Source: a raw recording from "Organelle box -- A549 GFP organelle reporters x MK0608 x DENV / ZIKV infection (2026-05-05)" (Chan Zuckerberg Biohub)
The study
Live human lung adenocarcinoma A549 cells carry one GFP organelle marker and one mCherry virus reporter. Wells combine MK-0608, an inhibitor of viral genome replication, or its solvent DMSO with no infection or infection by dengue (DENV) or Zika virus.

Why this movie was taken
It is one of 16 fields of the uninfected, DMSO-treated well, a control for both virus and drug; nobody chose it for what it shows. Top left: GFP-TOMM20, mitochondrial outer membrane. Top right: label-free phase, one plane. Bottom left: mCherry pAL40, a DENV infection sensor; from general knowledge, such sensors sit in the endoplasmic reticulum and move to the nucleus when cut by viral protease. Bottom right: merge, GFP green, mCherry magenta. Spinning-disk confocal, 0.353 µm per pixel. Only four frames, at 0, 6, 12 and 18 h after the first, so cells may move, divide or detach unseen. GFP is a maximum projection that may miss part of the cells' depth. Fluorescence is reduced in size, with gamma 0.7 and fixed contrast; bright parts can saturate. Bleaching, drift and focus are uncorrected.

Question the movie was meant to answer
Without virus or drug, how do the cells, their mitochondria and the sensor signal look over 18 h, and does anything change?

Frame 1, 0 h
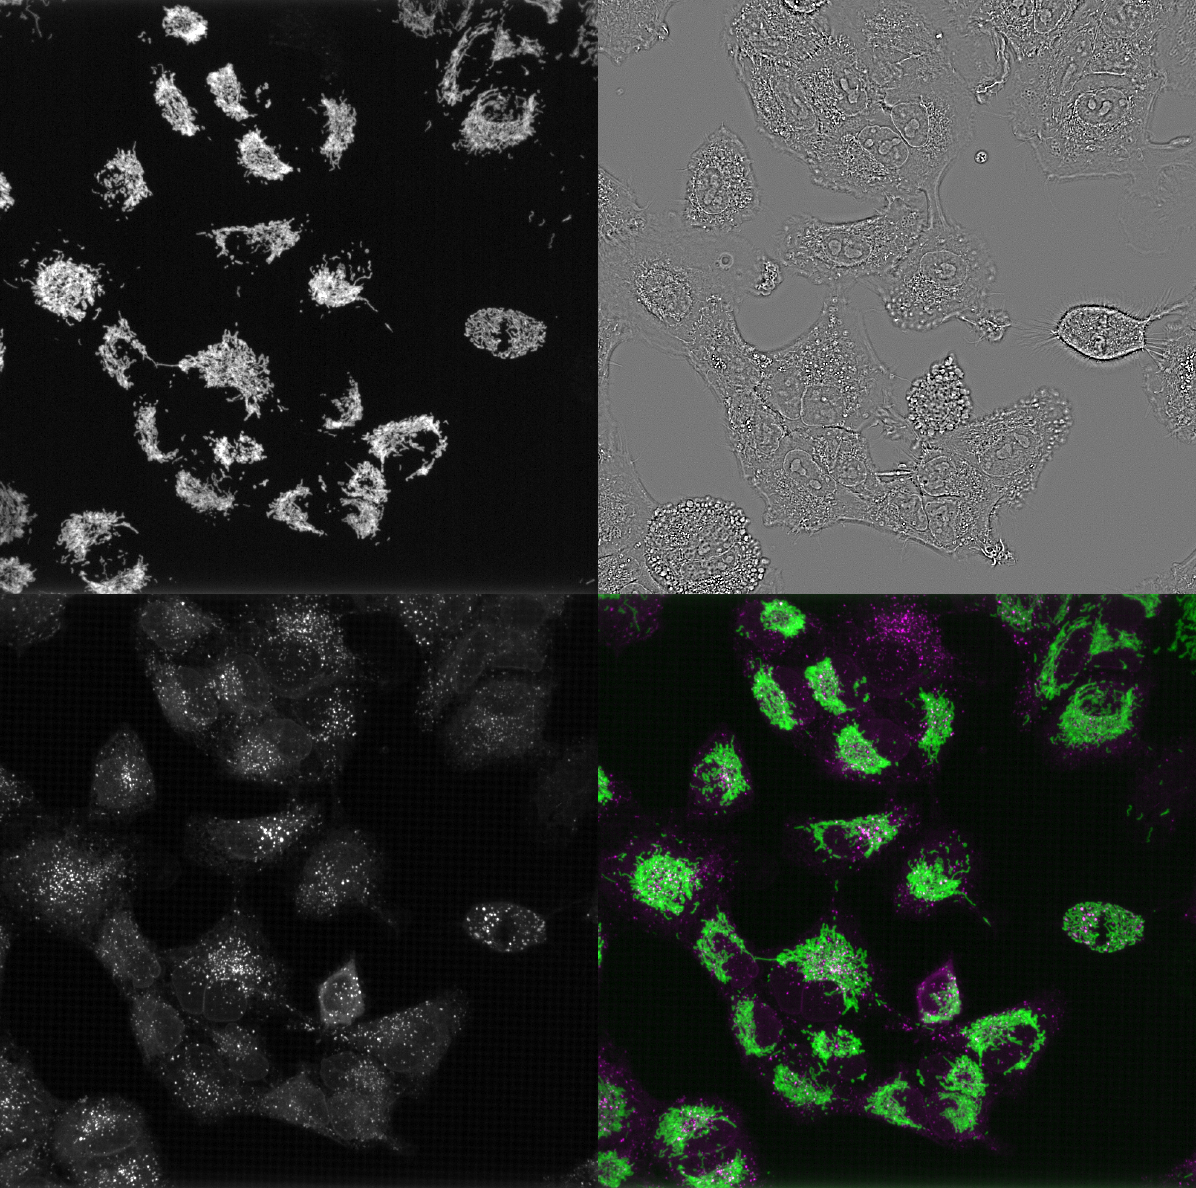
These A549 cells are spread, lung-derived epithelial cells growing as loose islands, with roughly a third of the substrate still bare. Their mitochondria, outlined by GFP-TOMM20, supply ATP and constantly move, fuse and divide along the cytoskeleton. Sensors of this kind are anchored to the endoplasmic reticulum until a flavivirus protease releases a nuclear-targeted fluorescent part (PMC9640912). With neither virus nor drug here, the well tests how much cells, mitochondria and sensor change on their own over 18 h.

At the start most cells look healthy: they are flat, with clear nuclei and nucleoli in phase. Their mitochondria form dense tubular networks, often massed on one side of the nucleus, while thin outer regions hold few; one strand runs out into a narrow process. No nucleus is filled with sensor, as expected without protease. Faint sensor rims outline many nuclei, which fits the nuclear envelope being part of the ER, and sampled nuclei average about 0.6 of the mitochondria-rich cytoplasm. Bright puncta cluster beside nuclei, probably lysosomes or related vesicles holding acid-resistant mCherry. A cell in the upper island has puncta but almost no TOMM20 signal, so reporter expression varies.

A few cells differ. An isolated oval cell, held by retraction fibres, has a gap across its mitochondria and sensor, perhaps marking chromosomes in mitosis. A compact cell beside the lower island, with raised diffuse sensor, and a large cell at the lower left edge are both rimmed by round beads about 2 µm wide. The beads bulge past the mitochondria and most of the sensor, so they are probably surface blebs. Blebbing accompanies spreading and cytokinesis as well as death (PMC6391022), so it does not by itself show that these cells are dying.

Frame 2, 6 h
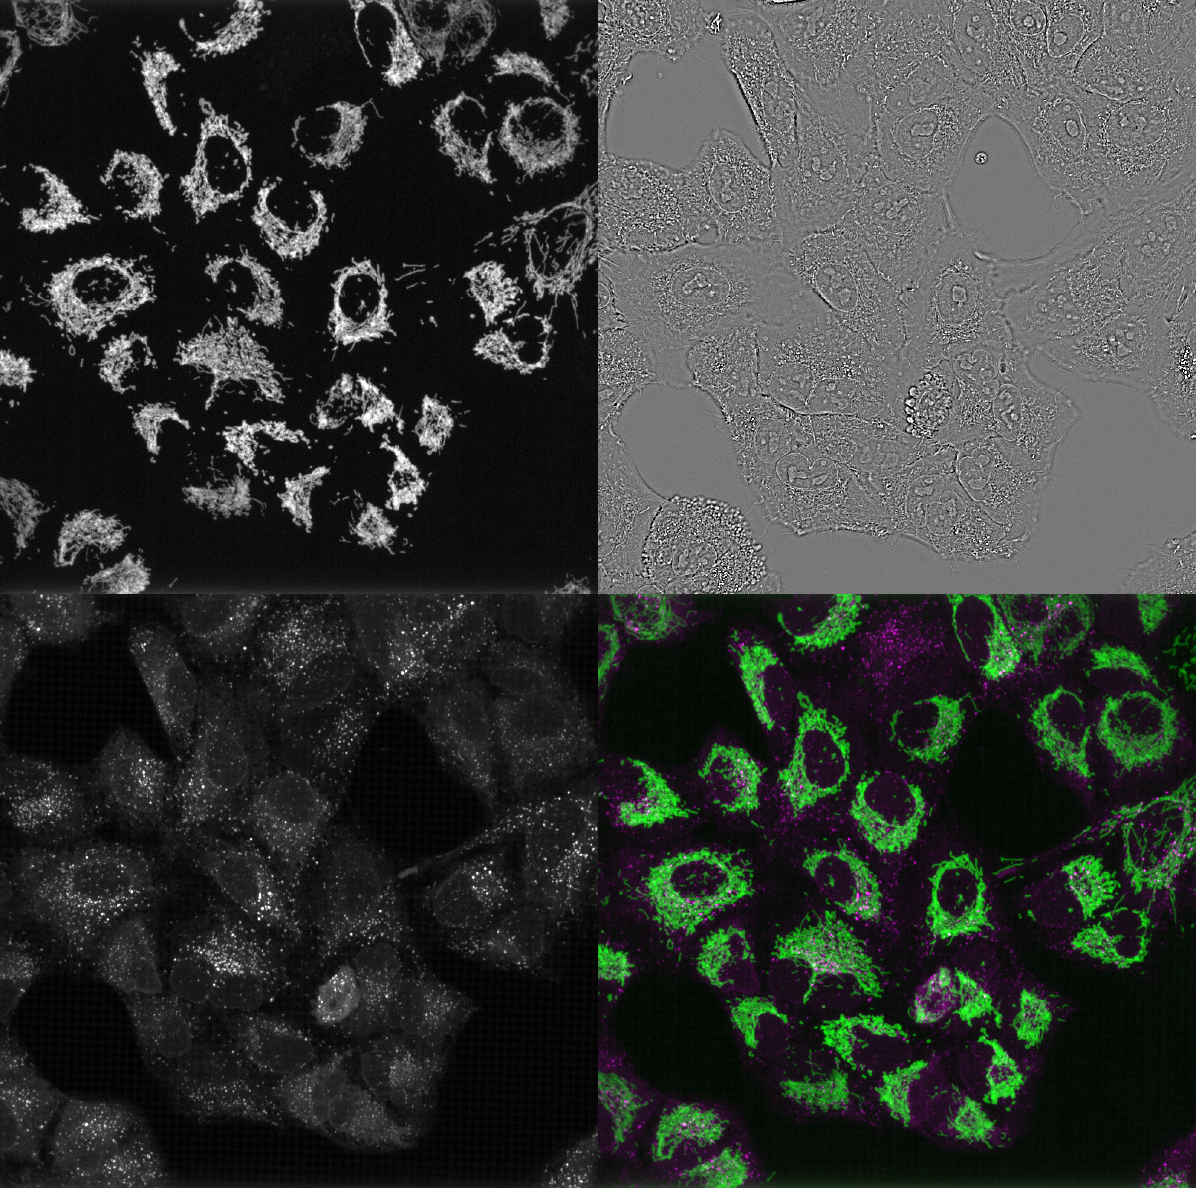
The cells are spreading and migrating from separate islands toward a more continuous sheet: bare substrate falls from nearly 30% to about 16% of the field, left as three pockets and one broad opening at the lower right. Crawling and new adhesion probably drive this, and division may add cells. Where the isolated oval cell stood there are now two flat neighbours, each with its own nucleus and mitochondrial network. They are probably its daughters, which supports mitosis, although the division itself fell between frames.

Mitochondria remain tubular, but in many cells they now form crescents or rings around a clear nuclear area. Flattening probably moves them from above the nucleus to its sides. At the right edge, long tubules run along a cell's narrow process, probably on microtubules.

Sampled nuclei still average about 0.6 of the sensor in mitochondria-rich cytoplasm, and none has filled; puncta persist, and the TOMM20-poor cell still has them. The compact beaded cell keeps raised sensor and now lies among neighbours, still beaded along one side, with mitochondrial tubules only slightly dimmer than average. Its nucleus and cytoplasm hold similar sensor levels, probably because cytoplasm overlies the nucleus in so compact a cell. It has not detached. The large beaded cell at the lower left is also still attached, with ordinary tubular mitochondria.

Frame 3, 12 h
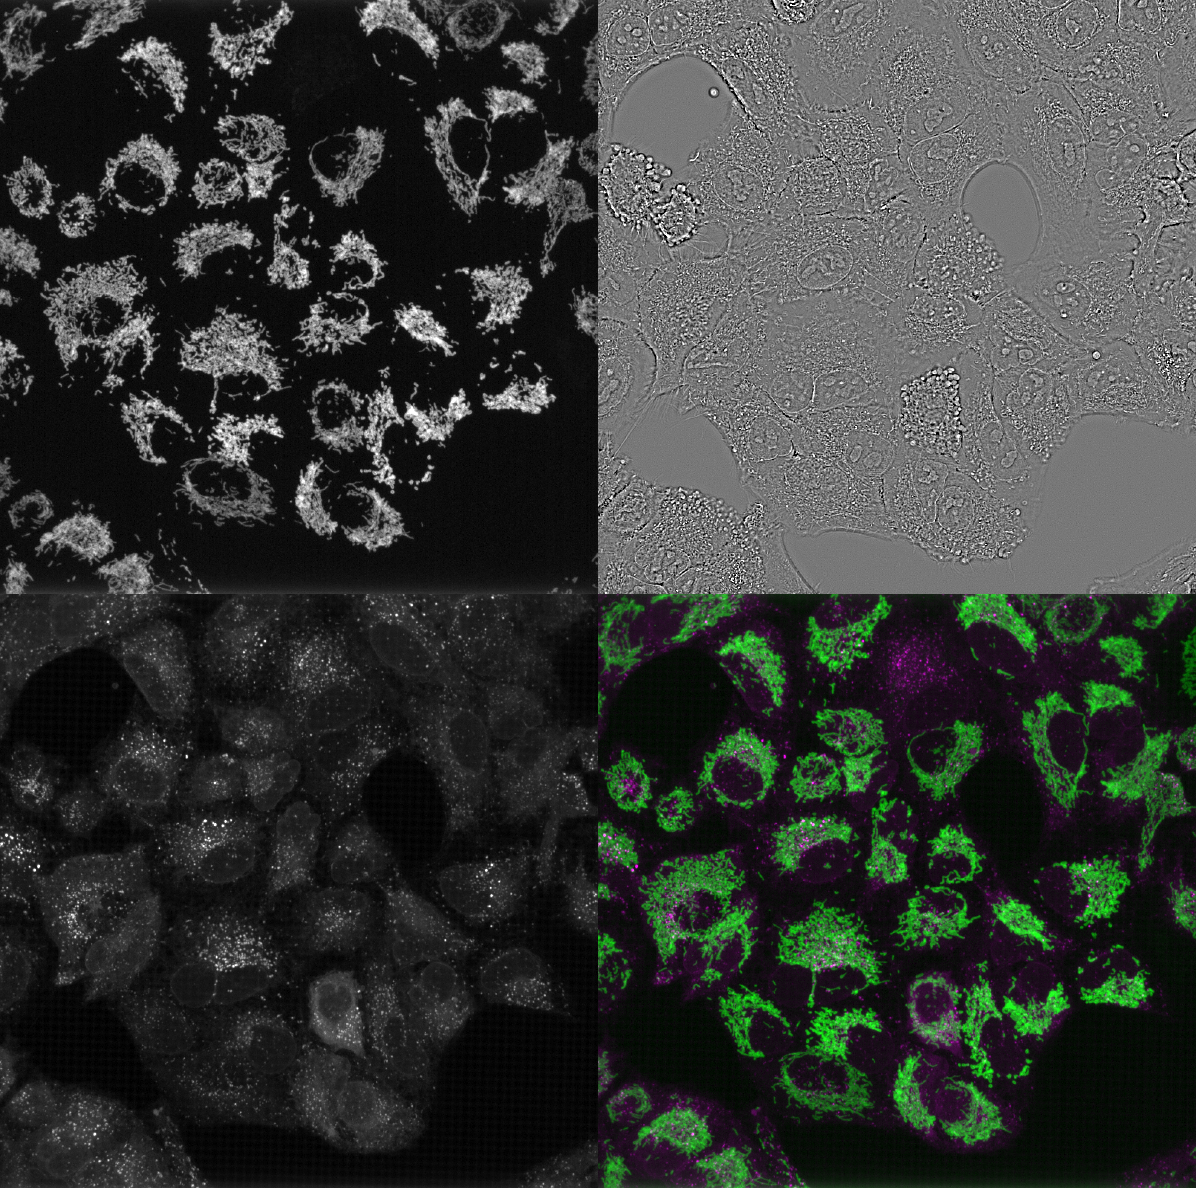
The cells are closing the sheet: neighbours now cover the channel between the lower island and the right-hand cells, and the two upper pockets of bare substrate have shrunk by about a third and a half to smooth ovals. Crawling into free space explains this, probably helped by division. Several small cells now lie in adjacent pairs with compact mitochondrial networks. The rounded pair at the left, rimmed with blebs, stands where a single flat cell lay at 6 h and may be its recently divided daughters still flattening, though stress could look similar, and no division was captured.

Near the centre, one mitochondrial fan still caps two adjoining nuclei with a strand running between them. The sensor draws two nuclear rims that touch with almost no cytoplasm between, so this is probably a binucleate cell. Mitochondria elsewhere remain tubular, without widespread fragmentation.

The beaded cell is larger, its sensor-bright body having grown by about a third since 0 h, and its slightly dim mitochondria now surround a clearer nuclear area. Its survival, spreading and renewed order weaken any suggestion that it was dying. It keeps raised diffuse sensor, but its nucleus is now about half as bright as its cytoplasm, and no nucleus clearly exceeds its cytoplasm, as expected without viral protease.

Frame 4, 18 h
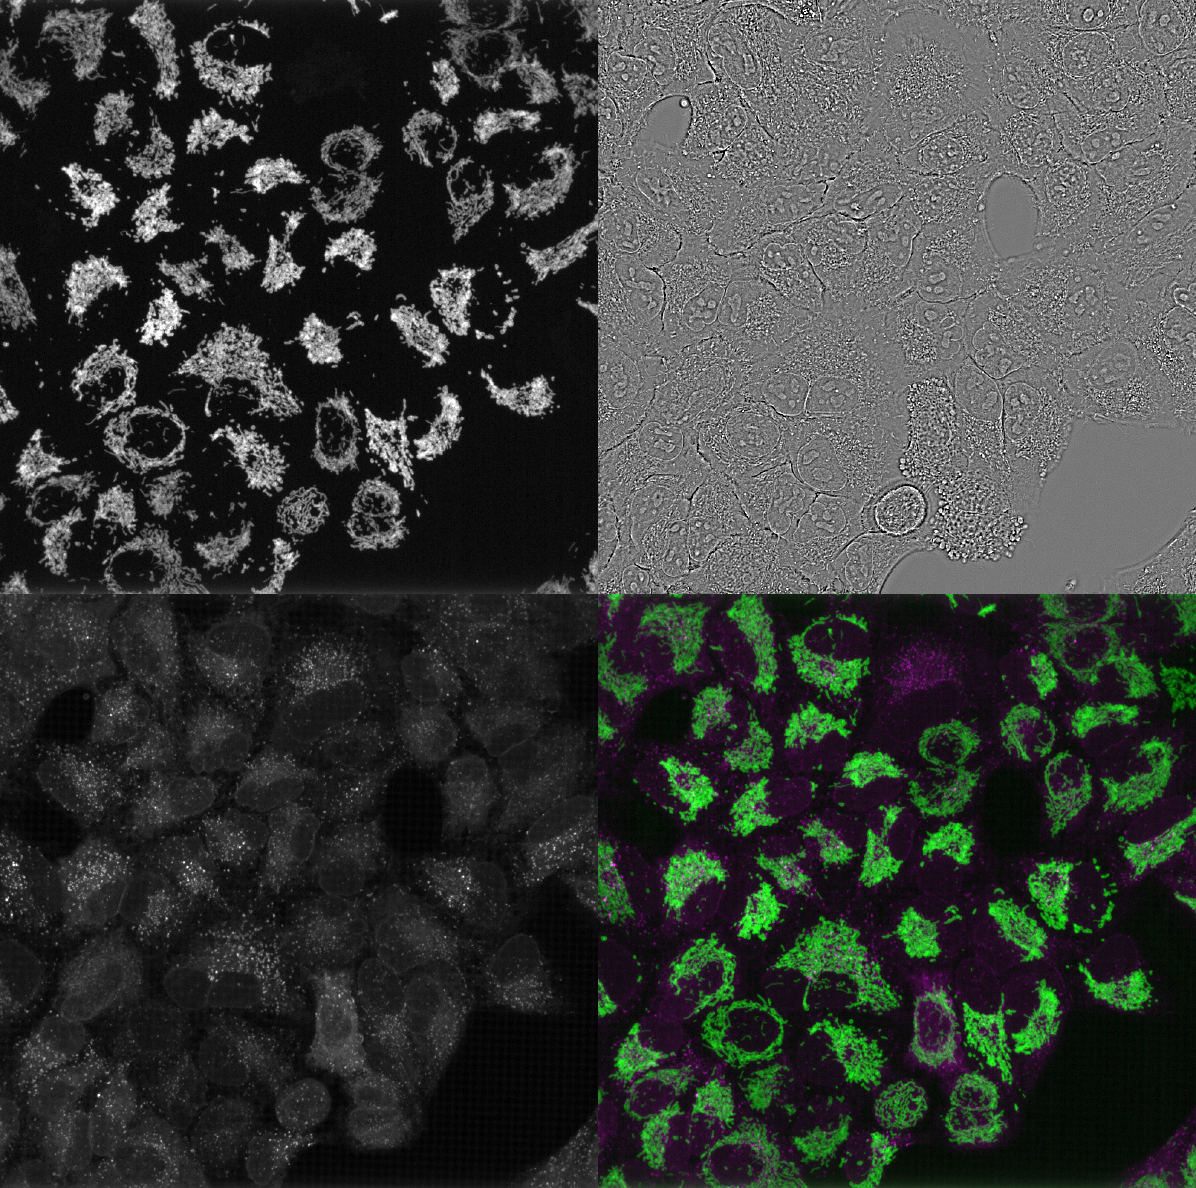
The cells have nearly closed the sheet: the lower-left gap is covered, the two upper pockets are smaller, and about 7% of the field stays bare, almost all at the free edge that remains at lower right. Spreading, crawling and probably division pack the cells closer, and many mitochondrial networks are now compact caps beside nuclei.

Near that edge, one cell has rounded up with curled mitochondrial tubules throughout and no clear nuclear space. It is probably in early mitosis, but chromosomes are unlabelled and early detachment could look similar. The blebbed left-hand pair is no longer rounded, and flat cells occupy the area, which favours daughters flattening over dying cells. The central fan still caps two nuclei, supporting a binucleate cell.

The beaded cell has elongated and its mitochondria ring the nucleus. Below it, two abutting nuclei, each ringed by mitochondria, sit in a body now covered in beads. At the lower left, where a large beaded cell bordered the gap, the cells now filling the area have smooth outlines. The beading therefore appears and disappears locally while cells stay attached, which suits surface blebbing better than stored material.

Sensor puncta persist at similar numbers per cell area, but the brightest have faded to about half their 0 h intensity, while the diffuse sensor has not dimmed. Sampled nuclei still average about 0.6 of the mitochondria-rich cytoplasm, and none clearly outshines it. Over 18 h, therefore, this control changes mainly through crowding and cell shape, without widespread mitochondrial fragmentation or a protease-like sensor response.

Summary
Uninfected A549 cells fill free substrate by spreading, crawling and probably dividing, while mitochondria rearrange around their nuclei. Bare substrate falls from about 29% of the field at 0 h to 16, 12 and 7% at 6, 12 and 18 h. The islands have largely joined by 6 h, and the widest free edge stays at lower right. Separate TOMM20 networks rise from roughly thirty to between fifty and sixty by eye, consistent with proliferation, although immigration could contribute. Two flat neighbours at 6 h, where an oval cell stood at 0 h, are probably its daughters, a rounded pair at 12 h may be another division, and a rounded cell at 18 h is probably in early mitosis; no division was captured.

Mitochondria stay mainly tubular, and the share of signal in small fragments stays near 6 to 7%. Crescents and rings become common at 6 h as cells flatten, and compact caps accompany crowding at 18 h. The sensor remains diffuse, with rims around nuclei that fit an ER location, and with puncta, probably in lysosome-related vesicles. Sampled nuclei average about 0.6 of the mitochondria-rich cytoplasm at all four times.

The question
The movie answers partly. Tracked cells stay attached, with largely intact mitochondrial networks and no clear nuclear sensor accumulation. The clear change is crowding, strongest between 0 and 6 h and continuing through 18 h, with mitochondrial layout changing alongside it. Two other fields of this well also fill in, so infected wells should be compared at matched times and densities. The brightest puncta fade to about half by 18 h at unchanged density per cell area, while diffuse sensor does not dim. Puncta fade in those fields and in one drug-treated field too, so this is a shared drift; bleaching balanced by synthesis, focus or vesicle turnover could explain it. Six-hour gaps hide divisions, deaths and mitochondrial dynamics, and gamma and saturation limit intensity comparisons. A dozen or more sampled nuclei per frame in one field, without an infected comparison, cannot set the sensor's false-positive rate. Without a solvent-free well, a DMSO effect cannot be isolated.

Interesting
1. Beaded surfaces may be a survivable, reversible state. The compact beaded cell of 0 h apparently persists, enlarges and elongates by 18 h; a neighbouring two-nucleus body becomes beaded, and a large lower-left cell is beaded through 12 h before smooth cells fill its place. The beads bulge past mitochondria and most sensor, so blebs fit best. Lamellar bodies are less likely: A549 cells formed them only after weeks of differentiating culture (PMC5085087). Confidence is moderate for survival and blebs, low for cause. Test with frequent imaging plus membrane, lipid-droplet, lysosome and death dyes.

2. A probable binucleate cell keeps one mitochondrial fan over two nuclei for 18 h, with little movement and no visible division. Their sensor rims touch with almost no cytoplasm between. It may reflect failed cytokinesis or fusion, but two tightly joined cells remain possible. Confidence is moderate to high. Test with membrane and DNA dyes and longer tracking.

3. A broad upper cell stays nearly TOMM20-negative while keeping sensor puncta in all frames. Reporter silencing or loss seems likelier than absent mitochondria; the puncta are also unlikely to be GFP bleed-through. Confidence is high for low reporter signal, low for mechanism. Test with a mitochondrial dye, antibody against endogenous TOMM20, and a lysosomal marker.

